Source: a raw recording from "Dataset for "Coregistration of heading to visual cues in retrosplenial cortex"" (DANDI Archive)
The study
The authors image calcium activity in posterior dysgranular retrosplenial cortex of awake head-fixed mice, in local excitatory neurons or incoming axons, while heading relative to a chamber with wall cues changes. It asks how this cortex aligns the sense of heading with visual landmarks.

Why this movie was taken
It is one of many recordings collected with different cues and ways of changing heading, not chosen for its content. A motor turns wall and floor around male mouse SKKS080; the star-and-bar pattern repeats every 180 degrees. This is the first rotation block, lit according to the protocol. Excitatory neurons express GCaMP6s (Emx1-Cre), brighter when calcium rises with firing. Left: fluorescence. Right: dF/F against each pixel's 25th percentile, black -18.2%, white +128.3%. 150 frames, 0.4 s apart (59.6 s), each averaging 4 raw frames; timing assumes 10 frames/s, though the file states about 20. Pixels 2.18 µm; central crop. Heading starts at 148 degrees; full turns end at 16.4, 32.0 and 47.8 s. Cue positions were not recorded. Sideways motion was corrected; focus shifts remain and can change the whole field. The clip covers raw frames 1-600 of 1950.

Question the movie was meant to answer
Which cells, if any, change in fluorescence as the chamber turns, and does their timing bear any relation to heading or to the repeating wall pattern?

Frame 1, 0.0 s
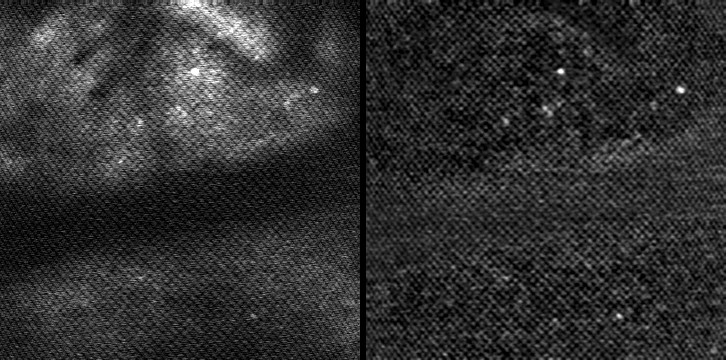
The excitatory neurons of posterior dysgranular retrosplenial cortex sit where visual and head-direction signals meet. Work elsewhere shows that cells here can fire in relation to heading, landmarks or both. In these neurons, spikes open voltage-gated calcium channels, and the calcium that enters binds GCaMP6s and brightens it. The sensor decays over about a second or more, so it blurs individual spikes into slow transients.

Because the mouse's head is fixed while the chamber turns, its vestibular organs should report no head turn, leaving vision as the main cue to changing heading. A cell following the 180-degree pattern should respond twice per turn; one holding a unique heading should respond once.

At the start activity is sparse: a few compact spots, probably somata or bright processes, stand well above their own baselines, the strongest two in the brighter tissue and a weaker one across the dark band. That band is probably a large vessel, whose blood carries no GCaMP and absorbs light. Diffuse glow around the spots probably comes from labelled neuropil and out-of-focus cells. Most tissue is near baseline, and a faint rise along the vessel margin could be a focus shift. One frame cannot link any cell to heading.

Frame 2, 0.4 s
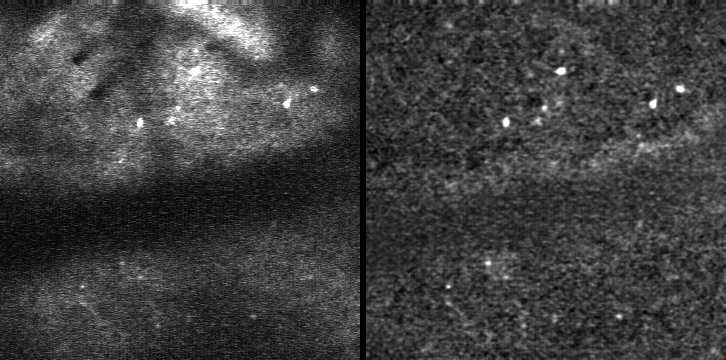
Several excitatory neurons probably fired within this one 0.4 s step. Two compact structures in the brighter tissue, both only faintly raised at the start, now stand far above their own baselines, joining the pair already active. GCaMP6s can rise this fast after a short burst, and these sites gain far more than their surroundings, which fits separately driven cells.

They do so on top of a shared rise, however. Tissue on both sides of the large vessel brightens by nearly a fifth, and even the dark band, which holds no labelled cells, gains about a tenth. Spiking in single neurons cannot produce that, so a change of focus or of signal strength probably contributes; across the vessel, fine spots and a thin neurite-like line appear while the earlier spot fades, as if a slightly different plane came into view. The strongest gains need a decay to confirm them as calcium transients.

At about 23 degrees per second, heading could have changed by only about 9 degrees. These onsets therefore cannot yet be tied to heading or to the wall pattern; arousal or turn onset could also contribute.

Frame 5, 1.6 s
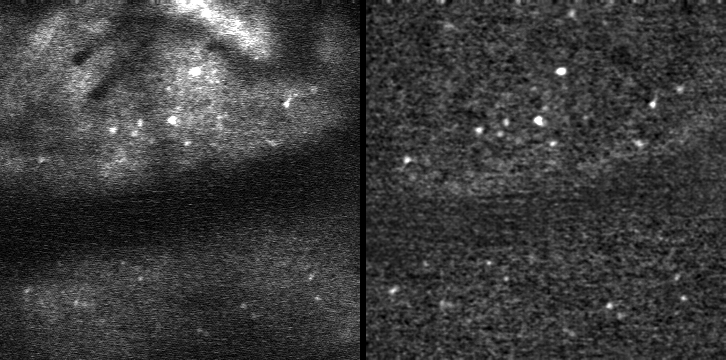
Activity is passing from some excitatory neurons to others rather than rising everywhere. One central cell, weaker at 0.4 s, climbs and stays high, while its neighbour and the outermost right-hand spot lose signal, falling to roughly two thirds and one half of their peaks by 1.6 s. Falls of this size fit firing that has stopped, with calcium being pumped out and GCaMP6s dimming over about a second. Cells at different depths could also trade brightness if the plane moved, and the glow along the vessel margin weakens, so focus is not excluded. The upper central cell stays bright, so it probably keeps firing.

Another active cell on the right shows a short process, probably a dendrite. By 1.6 s two cells further left, one left of centre and one near the tissue's outer end, have risen abruptly, and weaker spots appear on both sides of the vessel, which could be new firing or a small plane shift.

Heading has changed by roughly 27 degrees. A succession like this could come from cells preferring different headings, but only repeats on later half or full turns can test that.

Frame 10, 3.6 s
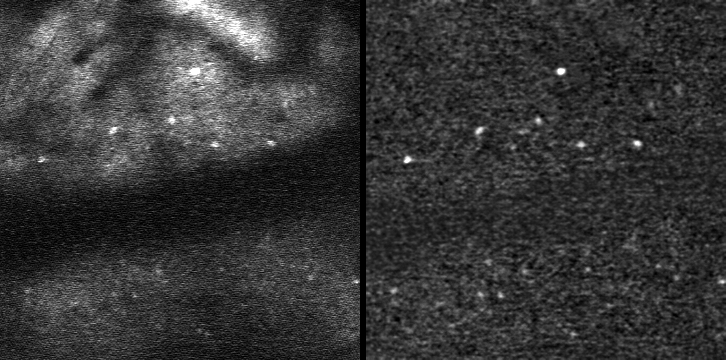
The active set of excitatory neurons keeps changing, but several cells now hold their calcium high. The upper central cell has stayed bright since 0.4 s, across roughly 70 degrees of turning, so it either fires over a broad range of headings or follows something else, such as arousal. Two cells further left also stay active, the outermost reaching its peak at 2.0 s. Beside the large vessel, one cell emerges by 2.4 s and peaks at 2.8 s; its neighbour, about 120 µm further right and already raised, peaks over the same steps. Both persist more weakly, which fits new bursts followed by slow decay.

The central cell dims over two steps to 2.8 s, a rate calcium clearance could explain, then recovers at 3.2 s just as that vessel-side pair dips. A fresh burst would account for the recovery, but cells at different depths can also trade brightness when the plane moves, so focus may contribute.

The first half-turn repeat is still seconds away, so tuning remains untested.

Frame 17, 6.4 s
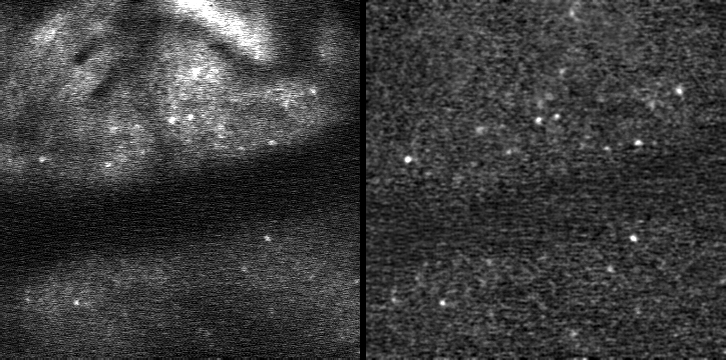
The upper central excitatory neuron has probably ended a long bout of firing. It stays bright until 4.8 s, is much weaker by 5.6 s and faint now, so its high-calcium period spanned roughly 100 degrees of turning. That could be a broad heading field, but a bout of arousal would look the same.

Other cells take over at different times. One vessel-side cell peaks near 4.4 s and fades, while a small group across the vessel brightens around 4.4 to 4.8 s, then dims. A cell at the far vessel margin is strong from 5.6 s, followed by another deeper in that tissue at 6.0 s.

The central cell, nearly lost after 4.0 s, is bright again alongside its neighbour, well short of a half turn after its first rise. That does not fit simple 180-degree tuning, unless focus hid it meanwhile: the left outermost cell and the other vessel-side cell also dip and recover, suggesting some shared plane movement.

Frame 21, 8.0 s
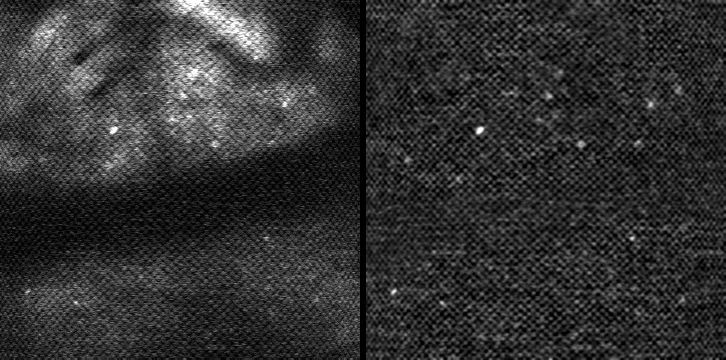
Firing has passed to another set of excitatory neurons as the chamber nears its first half turn. A left-central cell, weaker at 6.4 s, climbs from 7.2 s and is now the brightest. On the right, a cell with a short process, probably a dendrite, rises from 6.8 s, peaks around 7.2 to 7.6 s and dims. Calcium entering soma and dendrite together would fit a burst, unless the process briefly drifted into focus.

The central pair falls stepwise from 6.4 s, as GCaMP6s should after firing stops. The far-margin cell loses about a third of its signal in the first step and more over the next two, also within the range of calcium clearance. The sudden loss at 8.0 s of the left outermost cell and the outermost right-hand one is less clear: the whole field dims in the same step, by several per cent, and patterned noise strengthens, so it may be partly an imaging effect.

With turns lasting about 15.8 s, headings from the first seconds are only now coming opposite. The upper central cell has faded rather than returned, but it is too early to reject 180-degree tuning.

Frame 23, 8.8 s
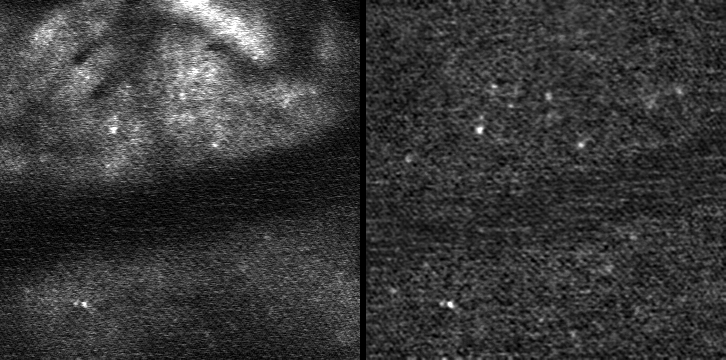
The clearest new activity is across the large vessel, where a compact structure, probably an excitatory neuron or one of its processes, brightens abruptly at 8.8 s. Its weaker neighbour was already visible and changes less, so a burst of calcium entry is plausible, but a slow decay is needed to confirm it. Another spot nearby and one at the far vessel margin fade over the same steps, as GCaMP6s would after firing stops.

The left-central cell dims and returns within two steps. GCaMP6s decays too slowly for that, so a small plane shift probably contributes, and may also explain the tiny spots now visible near it. A vessel-side cell stays raised and brightens slightly.

The right-hand and left outermost cells remain weak although the patterned noise has cleared, so noise does not explain their loss. The wall pattern is now at about its first repeat, but the opening activity has not obviously returned as a group; one half turn is insufficient to judge tuning.

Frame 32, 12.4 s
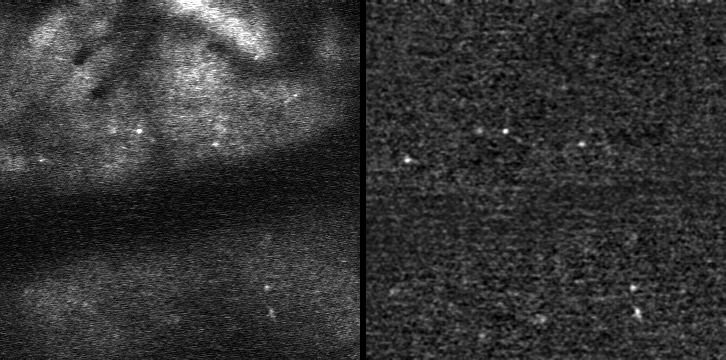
Several excitatory neurons complete calcium transients while others start, so the active set keeps turning over. Across the vessel, the pair bright at 8.8 s gives the clearest case: it dims gradually and is nearly gone by 12.0 s, the slow decay needed to support real activity. The vessel-side cell brightens by 9.6 s and peaks around 10.0 to 10.4 s, but still holds about two thirds of its peak at 12.4 s. That is slower than GCaMP6s usually clears after one burst (half-decays near 0.4 to 0.65 s in other GCaMP6s mice, PMC4177405), so some firing probably continues.

The left-central cell stays high through 11.2 s, then falls to about half. A separate spot beside it appears at 11.2 s and remains bright, so activity in that neighbourhood changes hands. The left outermost cell brightens again by 12.4 s, and two structures across the vessel are now raised.

The vessel-side peak comes close to a half turn after the 2.8 s peak at the same site, a first hint of 180-degree repetition. However, that site was just as bright near 4.4 s, so arousal, chance or residual focus movement remain possible.

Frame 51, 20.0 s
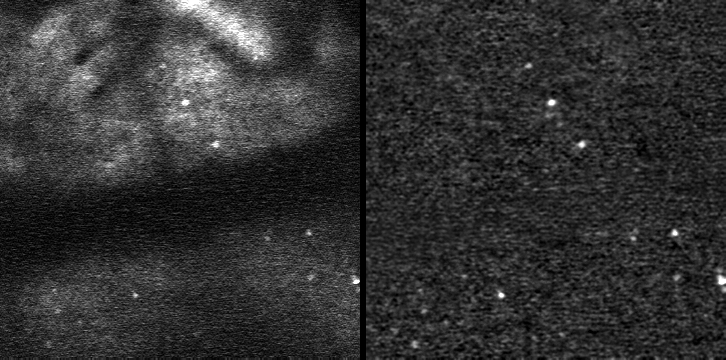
The first full turn ends near 16.4 s, so headings from the opening seconds are now recurring, and some excitatory neurons probably fire again at them. The vessel-side cell that peaked near 10 s rises afresh at 13.6 s, falls to a low level by 17.2 s, then surges at 18.4 s with a short process and remains bright now. The 10 and 18.4 s peaks are about a half turn apart, but the 13.6 s rise falls midway between them, so simple 180-degree tuning does not describe this cell. A bright central cell joins it from 19.2 s, while the left cells active at the matching phase of the first turn stay quiet, so the group does not simply repeat.

Across the vessel, one cell is bright from 14.8 s, declines after 17.6 s and has lost more than half its signal by now, a convincing long bout spanning roughly 70 to 90 degrees. Other cells nearby, and a structure at the tissue edge, then take over. Several small spots vanish together after 17.6 s, so focus movement probably still contributes.

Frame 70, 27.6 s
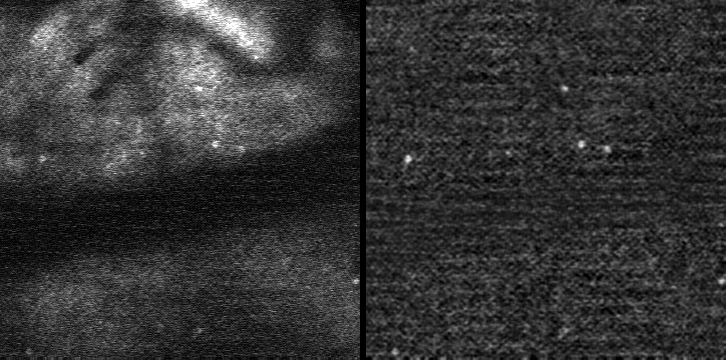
Excitatory neurons near the large vessel fire again, but not on a clean half-turn schedule. The vessel-side cell bright at 20.0 s is lost by 21.2 s and returns at 27.2 to 27.6 s; onset to onset is about 9 s, some 210 degrees, and it also rose at 13.6 s, between its half-turn-spaced peaks. Its next-door neighbour is raised around 25 to 27.6 s as well, so the two are not locked together.

A left-central cell behaves differently: calcium rises by 21.2 s, peaks near 22.0 s, rises again at 24.4 s and fades by 27.6 s. It lies about 60 µm from the cell active from 7 to 11 s; it was last bright in the first two seconds, well over a turn ago, so heading alone does not explain it. The left outermost cell also brightens a turn after 12.4 s, though its early activity fits less well.

Across the vessel, two structures dim stepwise after 20.0 s, as calcium is cleared. The vessel-side and central cells vanish as a cluster of spots appears between 21.2 and 22.4 s, including the site of the opening upper central bout. A plane shift could do this. From 26.4 s a different cell just below that site becomes bright.

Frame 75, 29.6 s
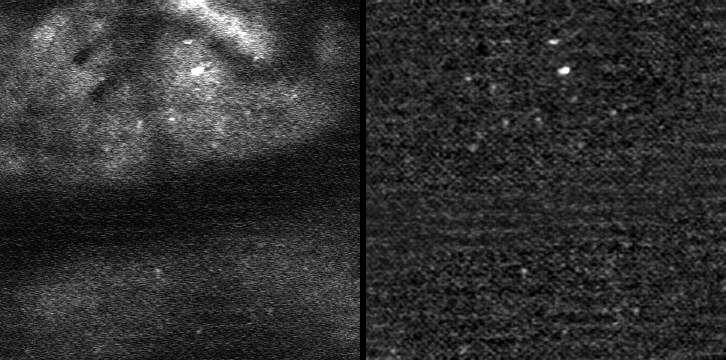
An upper central excitatory neuron starts the strongest calcium transient of this interval. It rises at 28.0 s, is bright by 28.4 s and stays high through 29.6 s, so repeated firing probably sustains it. A smaller structure above it, another cell or a process, brightens from 28.8 s. The new signal is elongated and centred about 12 µm to one side of the spot that was bright from 0.4 to 4.8 s, so it may be a neighbour of that cell and cannot be used to test whether the opening bout repeats.

The left outermost cell fades over three or four steps, consistent with calcium clearance after firing. The central cell about 40 µm below the new bright one, active since 26.4 s, also dims as its neighbour rises, so the two are not driven together.

The vessel-side cell dips at 28.0 s, peaks at 28.8 s and loses more than half its signal in one step at 29.6 s. That is fast for GCaMP6s, so focus movement may contribute. Its peak now comes about 10 s after the last one, well past a half turn.

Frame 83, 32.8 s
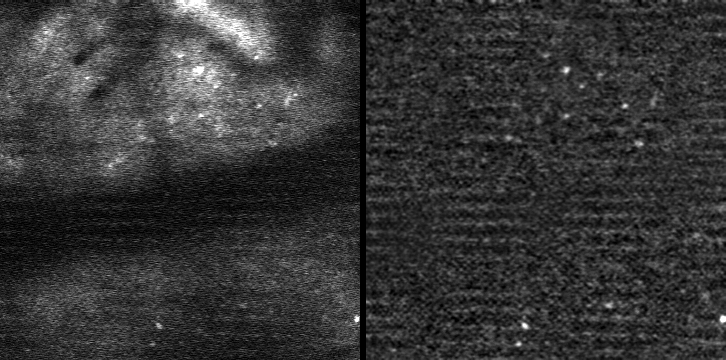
The upper central excitatory neuron is probably coming off its burst. Its calcium stays near maximum until 30.0 s and high to 31.6 s, dips at 32.0 s, then partly recovers by 32.4 to 32.8 s, so some firing probably continues. The smaller structure above it dims, recovers briefly at 31.2 s and fades, so it is probably not simply part of the same cell. The second full turn ended at 32.0 s, so headings from the opening bout are returning; the active focus still lies to one side of the opening one, which does not clearly reappear.

Across the large vessel, one structure and another at the tissue edge appear at 32.4 s, followed by the first one's neighbour at 32.8 s. This pair lies well over 100 µm from the one that lit up at 8.8 s, so it is a different pair and says nothing about repetition of that event.

A right-hand cell also strengthens at 32.4 s. However, several fine spots and a process emerge together and the whole field brightens slightly, so a plane shift probably exaggerates these onsets.

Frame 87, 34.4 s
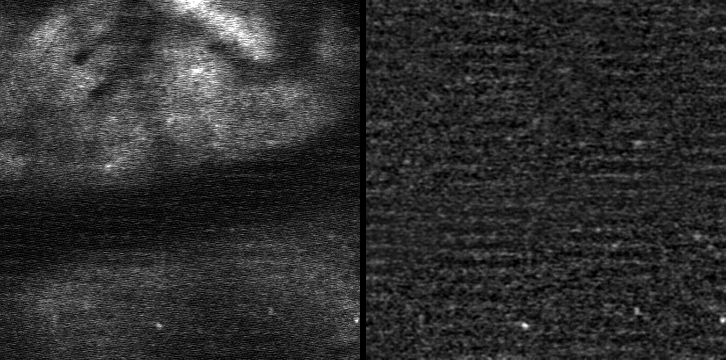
The brighter tissue is falling quiet as several excitatory neurons clear calcium together. The upper central cell stays bright until 33.2 s, then fades stepwise to near baseline by 34.4 s, as GCaMP6s should once firing stops. At the same headings in the opening seconds this neighbourhood was strongly active, but in a spot about 12 µm away, so the two bouts may belong to different cells.

A vessel-side cell is strongest at 33.2 s and dims gradually. It is the right-hand vessel-side cell that peaked near 2.4 s, about 120 µm from the one active at 27 to 29 s. It returns roughly two turns after that first peak and was weakly raised near 17.6 s, one turn ago, a loose hint of one response per turn, although it also brightened at 6.4 s.

The right-hand cell loses about half its signal in one step by 33.2 s and tissue detail softens by 34.4 s, so defocus may add to the quiet. Across the vessel, one cell of the pair and the edge structure stay raised while the pair's other member fades. That persistence makes their activity more convincing. Two far-margin spots flare at 33.2 s and fade unevenly, without a clear tuning relation.

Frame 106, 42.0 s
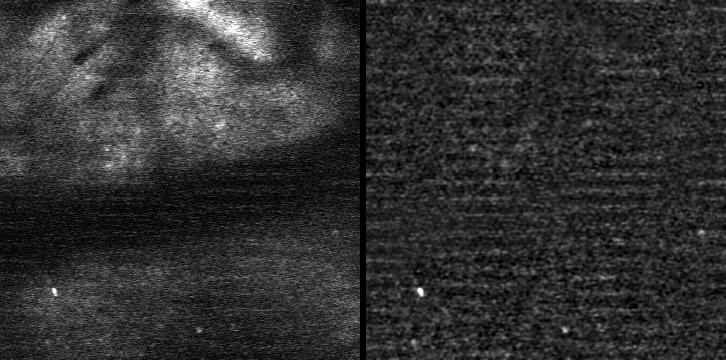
One excitatory neuron across the large vessel now dominates while the brighter tissue is quiet again. It is undetectable at 39.6 s, intense by 40.8 s and still strong at 42.0 s, so probably several spikes have driven calcium in and GCaMP6s stays loaded.

Before that, the previously active cells across the vessel fade, although an edge structure flares at 35.6 s before dimming. Little stands out by 36.8 s, when patterned noise could hide weak signals. A right-central cell is then bright from 38.4 to 39.6 s, dims at 40.8 s as its immediate neighbour brightens, and is lost by 42.0 s. That course fits a burst and calcium clearance. Clusters left of centre at 38.4 s and nearer the vessel at 40.8 s come and go together, so focus probably contributes.

One member of the pair seen at 32.4 s flares again at 39.6 to 40.0 s and its partner is weakly raised at 40.0 to 41.6 s, close to a half turn later. This is a tentative 180-degree match in a dim structure; the rest of the active set differs.

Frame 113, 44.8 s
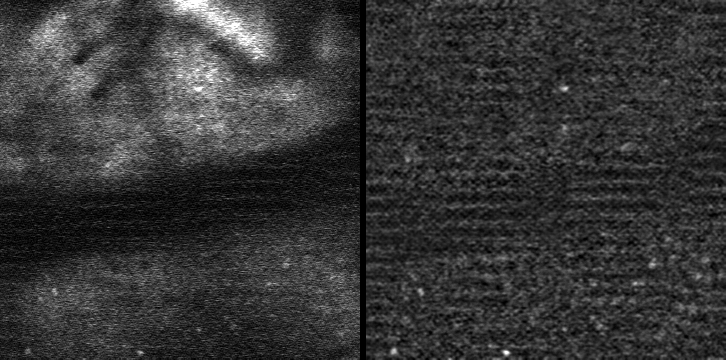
The dominant neuron across the large vessel has probably stopped firing. Its signal stays strong at 42.4 s, shrinks and dims through 43.2 s, and is weak by 44.0 s. That decline takes about two seconds, as expected when calcium is cleared and GCaMP6s releases it, so its abrupt onset near 40.4 s now looks like a real transient rather than a plane shift.

Activity passes to other structures. Two spots deep in the tissue across the vessel are clear by 44.0 s and persist. In the brighter tissue, an upper central spot appears at 44.4 s and remains. It matches the cell that was bright from 26.4 s, just below the neuron that rose near 28 s, and so returns about 18 s later, some two seconds beyond a full turn. That site was also moderately raised near 11.2 to 12 s, about one turn before its 26.4 s bout. This is loose evidence for one response per turn, weakened by a brief signal at 40.0 s.

Several fine spots across the vessel emerge together from 44.4 s. Focus probably contributes, and earlier patterned noise could have hidden the weaker ones.

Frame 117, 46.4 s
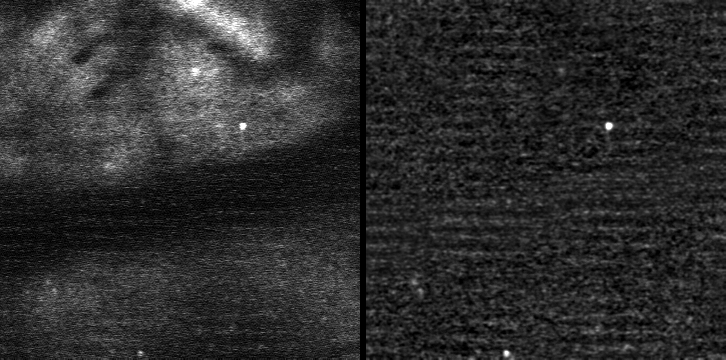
An excitatory neuron right of centre in the brighter tissue has probably just fired a strong burst. It is undetectable at 45.6 s, clear by 46.0 s and intense now, a stepwise rise fast enough for GCaMP6s. A faint line below it could be a dendrite. It sits at the same place as the right-central cell that brightened from 38.0 s, so it returns about a half turn later, as a 180-degree response would, although its onset still needs a slow decay.

The upper central spot fades after 45.6 s and is lost by 46.4 s, while a neighbour just above it appears at 45.6 s and weakens. The lower site also handed over to an upper one near 28 s, but that upper signal was centred about 9 µm away from this one, and the interval was nearly 18 s rather than one turn. This upper spot instead matches the site of the opening bout. The repeated order is therefore only weak support for heading tuning.

Across the vessel, one deep spot stays bright while the other and most fine spots fade. Selective loss fits calcium clearance, but focus probably contributes.

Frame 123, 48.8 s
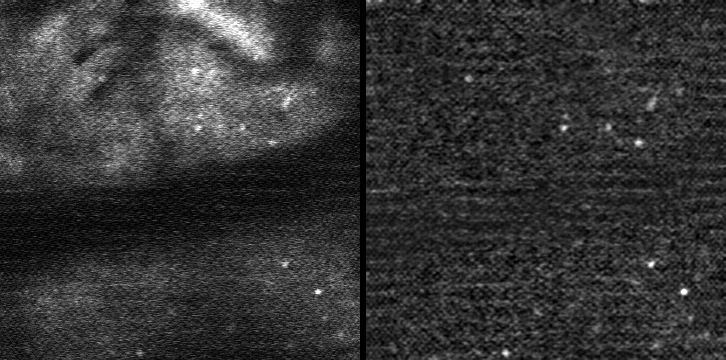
The excitatory neuron right of centre has passed the peak of a calcium transient, supporting the reading of its onset as real firing. It stays intense through 48.0 s and falls to about half by 48.8 s, as expected when firing stops, calcium is cleared and GCaMP6s dims.

Across the large vessel, one structure appears at 47.6 s and persists, and a second emerges at 48.4 s and brightens. They lie some 300 µm from the pair seen at 32.4 to 32.8 s and are other cells or processes. That earlier pair, which had reappeared near 40 s, does not light up again now although another half turn has passed, which weakens the tentative 180-degree match.

At 48.8 s a central pair, a vessel-side cell and a short process on the right appear together. This resembles the joint emergence near 32.8 s, one turn earlier. It could be shared activity, but a plane shift might mimic tuning. The deep spot across the vessel stays raised despite this.

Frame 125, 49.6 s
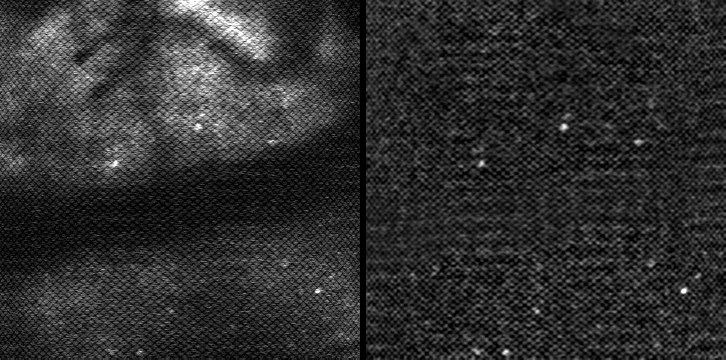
The neurons that emerged together at 48.8 s are now going separate ways, so a shared plane shift cannot fully explain them unless they lie at different depths. The lower member of the central pair is brightest at 49.2 s and remains strong, probably through continued spiking, while its upper companion remains weak. The vessel-side cell peaks at 49.2 s and then dims. The spot between them and the short process to the right fade quickly, perhaps too quickly for calcium clearance alone, so focus probably contributes, and stronger patterned noise may hide what is left.

This is the right-hand vessel-side cell that peaked at 33.2 s, about one full turn earlier. It also peaked near 2.4 s and was weakly raised near 17.6 s, so some signal has come within about 30 degrees of the same heading on all four turns. Other peaks, as at 6.4 and 28.8 s, do not fit, and plane movement remains possible.

A left-central structure near the vessel rises over two steps. Across the vessel, one of the two structures that appeared from 47.6 s fades while the other and the deep spot stay bright, so their calcium is not locked together.

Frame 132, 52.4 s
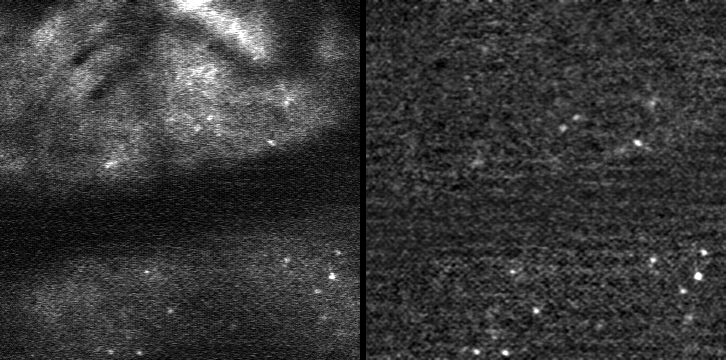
Across the large vessel, activity passes between neighbouring structures, probably excitatory neurons or their processes. The one bright at 49.6 s fades unevenly, while another about 45 µm away climbs from 50.8 s to become the strongest at 52.4 s. That rise fits calcium accumulating during a burst. The structure that appeared at 47.6 s and then faded, about 100 µm off, returns only weakly. The deep spot active since 44 s weakens near 50 s and recovers by 52.4 s, so it has been raised on and off for just over a half turn, too long for a narrow response to the wall pattern; a second deep spot, about 60 µm from it, joins from 49.6 s.

In the brighter tissue, an upper central cell flares at 50.0 s and dims over about a second, as GCaMP6s should. The central cell drops in that same step but is back by 50.8 s. The whole field is also dimmest at 50.0 to 50.4 s, so focus probably contributes.

At 52.4 s the vessel-side cell reappears with a faint process, beside a central pair whose lower member had already returned. This is only about 80 degrees after its last emergence, which weakens the one-turn repetition and favours plane movement or shared drive such as arousal.

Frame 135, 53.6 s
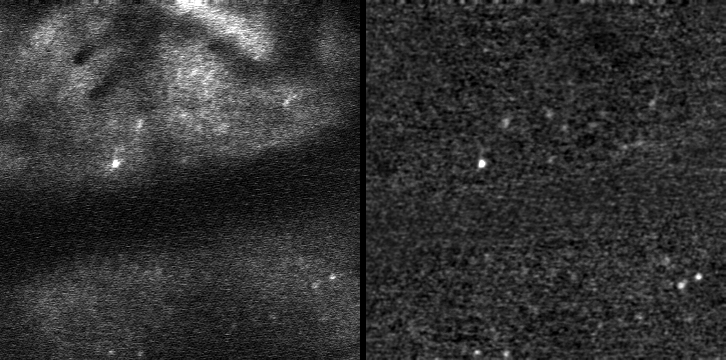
A left-central excitatory neuron beside the large vessel has probably begun a strong burst. It is only faintly raised at 52.4 s, bright by 52.8 s and intense through 53.6 s, with a short process, probably a dendrite, joining it. It is the structure that rose at 49.2 s, only about 80 degrees of turning ago, and lies roughly 100 µm from the left-central cell active near 22 s. Nothing comparable stood out at this site one turn ago, so heading alone does not explain its firing.

Focus clearly contributes elsewhere. At 52.8 s the upper central spot is replaced by one on the other side of its companion. The vessel-side signal drops in the same step and splits into two spots, which fade into a thin line by 53.6 s. I called this a cell, but it may be a neurite cutting through the plane.

Across the vessel, several spots weaken together, including a deep one, while the brightest survives dimmer and its neighbour strengthens by 53.2 s. That opposite change could be fresh calcium entry or the shifted plane.

